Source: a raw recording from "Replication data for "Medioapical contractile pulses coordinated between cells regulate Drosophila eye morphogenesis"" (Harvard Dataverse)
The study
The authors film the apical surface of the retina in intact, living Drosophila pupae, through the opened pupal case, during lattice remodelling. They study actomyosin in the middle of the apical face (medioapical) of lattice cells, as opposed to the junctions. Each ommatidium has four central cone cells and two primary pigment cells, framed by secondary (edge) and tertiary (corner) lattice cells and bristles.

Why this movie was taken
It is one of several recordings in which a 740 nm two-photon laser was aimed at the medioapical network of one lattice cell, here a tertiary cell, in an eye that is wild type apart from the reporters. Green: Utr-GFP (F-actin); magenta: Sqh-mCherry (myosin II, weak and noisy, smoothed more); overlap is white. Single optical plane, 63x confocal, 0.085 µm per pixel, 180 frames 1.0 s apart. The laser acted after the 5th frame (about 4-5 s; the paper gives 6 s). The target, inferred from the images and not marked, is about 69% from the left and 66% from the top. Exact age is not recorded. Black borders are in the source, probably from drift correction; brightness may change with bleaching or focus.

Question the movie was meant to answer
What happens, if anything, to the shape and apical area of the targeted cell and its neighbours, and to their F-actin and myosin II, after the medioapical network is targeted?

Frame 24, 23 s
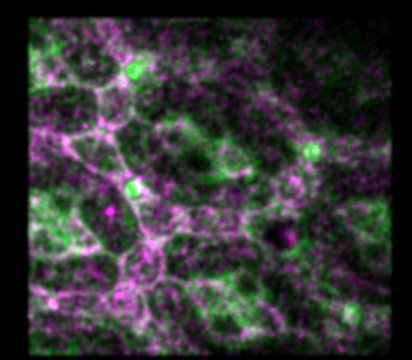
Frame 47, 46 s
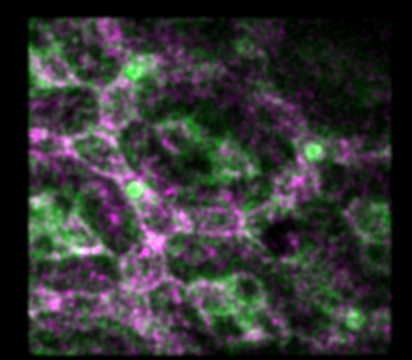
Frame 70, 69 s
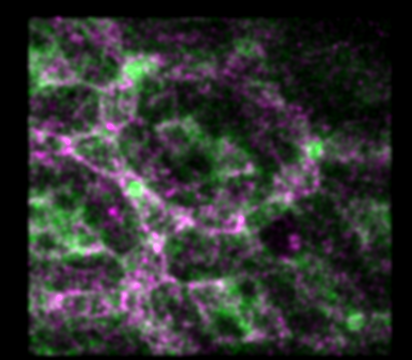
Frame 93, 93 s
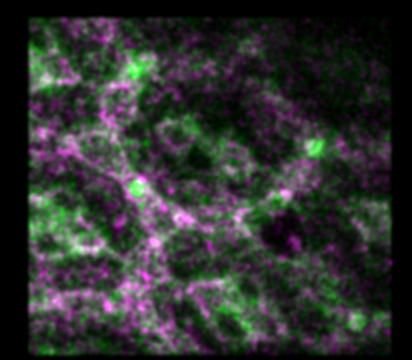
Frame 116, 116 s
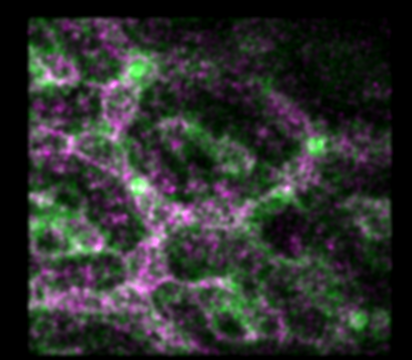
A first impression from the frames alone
The relaxed cell builds an F-actin rim with little myosin, clearest once widening has stopped. Seen: the medial gap opens in both reporters and the facing borders widen until about 93 s (notes: 3.9 to 5.7 µm). An F-actin-rich patch near the corner shared with the first edge cell is clear by about 93-98 s. It becomes a continuous arc by 139-162 s, and the opposite border sharpens as a thin F-actin line. Sqh-mCherry does not rise to match. Known: epithelial wounds often assemble actin together with myosin in a contractile purse string, so actin without myosin, in a cell that does not re-constrict, is a different response. Inference: the cell, or the primary pigment cell across the junction, may stiffen the stretched cortex and so help to stop expansion before contraction can resume. The notes put the start of the F-actin rise at either 30 s or 90 s, so whether reinforcement precedes the plateau is open.

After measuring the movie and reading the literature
Late actin line beside a laser-cut eye cell
In one of two laser-cut fly eye cells filmed with both markers, actin built up along one edge about 100 seconds after the cut without visible extra myosin; in the other cell the matching edge gained actin and myosin together.

Tests that are missing or came out against the finding come first. The repeat went against it: of two cells filmed with both reporters, only one shows actin rising without myosin. Ownership of the line, its cause and any mechanical role are untested; they need single-cell labelling, z-stacks and blocked actin assembly, and no unablated movie was available.

In the main movie the cut opened a gap that peaked near 14 µm2 at 71-91 s and then shrank to about 10 µm2. On the border facing the neighbouring ommatidium, bleach-corrected F-actin rose from 1.14 to 1.97 times the far field while Sqh-mCherry stayed at 1.02-1.12, with a sustained onset at 104 s. Eight untouched borders changed by 0.93-1.20. This border was bright in both channels before the cut (1.71, 1.87): actin is restored, with a small overshoot, and myosin is not. That is one of the three regions traced. The arc toward the primary cell gains 1.27-fold, barely outside the controls, and the corner patch gains myosin too, 1.88 to 2.8.

Could the handling of the data have made this? Windows of 10 s were averaged, the myosin channel is smoothed by 1.6 px, brightness was read from display-scaled images, and the tracker favours bright ridges. These could inflate the actin gain and dilute a thin myosin line; the ratios are therefore approximate. The line is also visible in single frames, and the same myosin channel shows a 2.5-fold rise in the sister movie. Far-field sharpness is constant, but local tilt in a single plane remains possible.

The proposed role, helping to stop expansion, is not supported. The lower gap edge halts near 60 s, before its actin rises. This is not a full refutation: the arc's onset (85 s) overlaps the plateau, and cell width may grow until about 150 s.

In the sister movie the matching border brightens in both channels (actin 0.63 to 1.70, myosin 0.62 to 1.58), together with the neighbouring primary cell and an uncut cell's border. In the main movie a strip of the neighbouring primary cell gains both reporters, though the rest of that cell does not, which weakens a cell-wide pulse as the explanation. Two of four single-channel movies end too early; of the other two, one has a bright rim.

My reading is late actin recovery at a perturbed border, probably mixed with activity next door. Actin outpacing myosin at a laser wound is known in HeLa cells (PMC6636100), and delayed junctional actin in frog embryos (PMC10918254). Only the setting is new, in one cell; the source paper could not be read.

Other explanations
1. Actin polymerisation at a wounded or stretched border without myosin (about 30%). For: flat Sqh on the lower border, while the same channel shows a 2.5x rise in the sister movie. Against: 0 of 1 repeat, and myosin rises at the corner patch.
2. Reinforcement that helps to stop widening (first reader; about 5%). Against: on the lower border actin rises (104 s) after that gap edge halts (about 60 s) and after the gap peaks. Not a clean refutation: the arc's onset (85 s) overlaps the gap plateau and whole-cell width is too noisy to time. The decisive test, blocking actin assembly, cannot be run here.
3. Local tilt, focus or measuring bias (about 15%). For: single plane, moving tissue, and a tracker that follows the brightest ridge, which favours a late bright line. Against: far-field sharpness is constant (G 0.142-0.147, R 0.137-0.141), and refocusing should raise both channels.
4. Recoiled medial actin piled at the edge: poor fit to the lower border, which rises about 100 s after the cut; may contribute to the early bright band at the upper one. The remainder is unassigned.

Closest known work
Nearest: PMC6636100 (opened). Laser-wounded HeLa cells gain Utr-reported F-actin while myosin light chain returns more slowly and never exceeds baseline. Same: actin without matching myosin. Differs: uniform over the wound, no edge enrichment, cultured cells.
PMC10918254 (opened in passages): after wounding in Xenopus embryos, apical F-actin rises in neighbours, then persistent junctional F-actin about 60 s later. Same: delayed junctional actin. Differs: organism, fast multicellular wave.
PMC9497110 (opened in passages): review of actin and actomyosin rings in cell wound repair.
PMC8156316, PMC4197445 (abstracts only): actin accumulates while myosin II leaves the wound, or myosin II does not contribute.
PMC12848579 (opened in passages): cites medial actomyosin pulses in lattice and primary cells.
PMC8908789: not open.
Left as new: only the place, one lattice-cell border in the living retina, in one cell.

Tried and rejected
Annulus around the segmented gap in six movies: contours leak into the dim right side of the main movie and the rim index there only returns to its start (1.07 to 0.73 to 1.07), so it does not support an overshoot; used for gap area and a coarse rim index only. In the sister movie the same annulus gives G 0.54 to 0.71 and R 0.42 to 0.60. G-R peak offset: late corner offset (2 vs -1 px) resembles an untouched border (1 vs -1 px), so not diagnostic of the owning cell. Junction width: too noisy to time a plateau. Sister-movie border endpoints were set by eye and their tracks were not overlaid for checking.

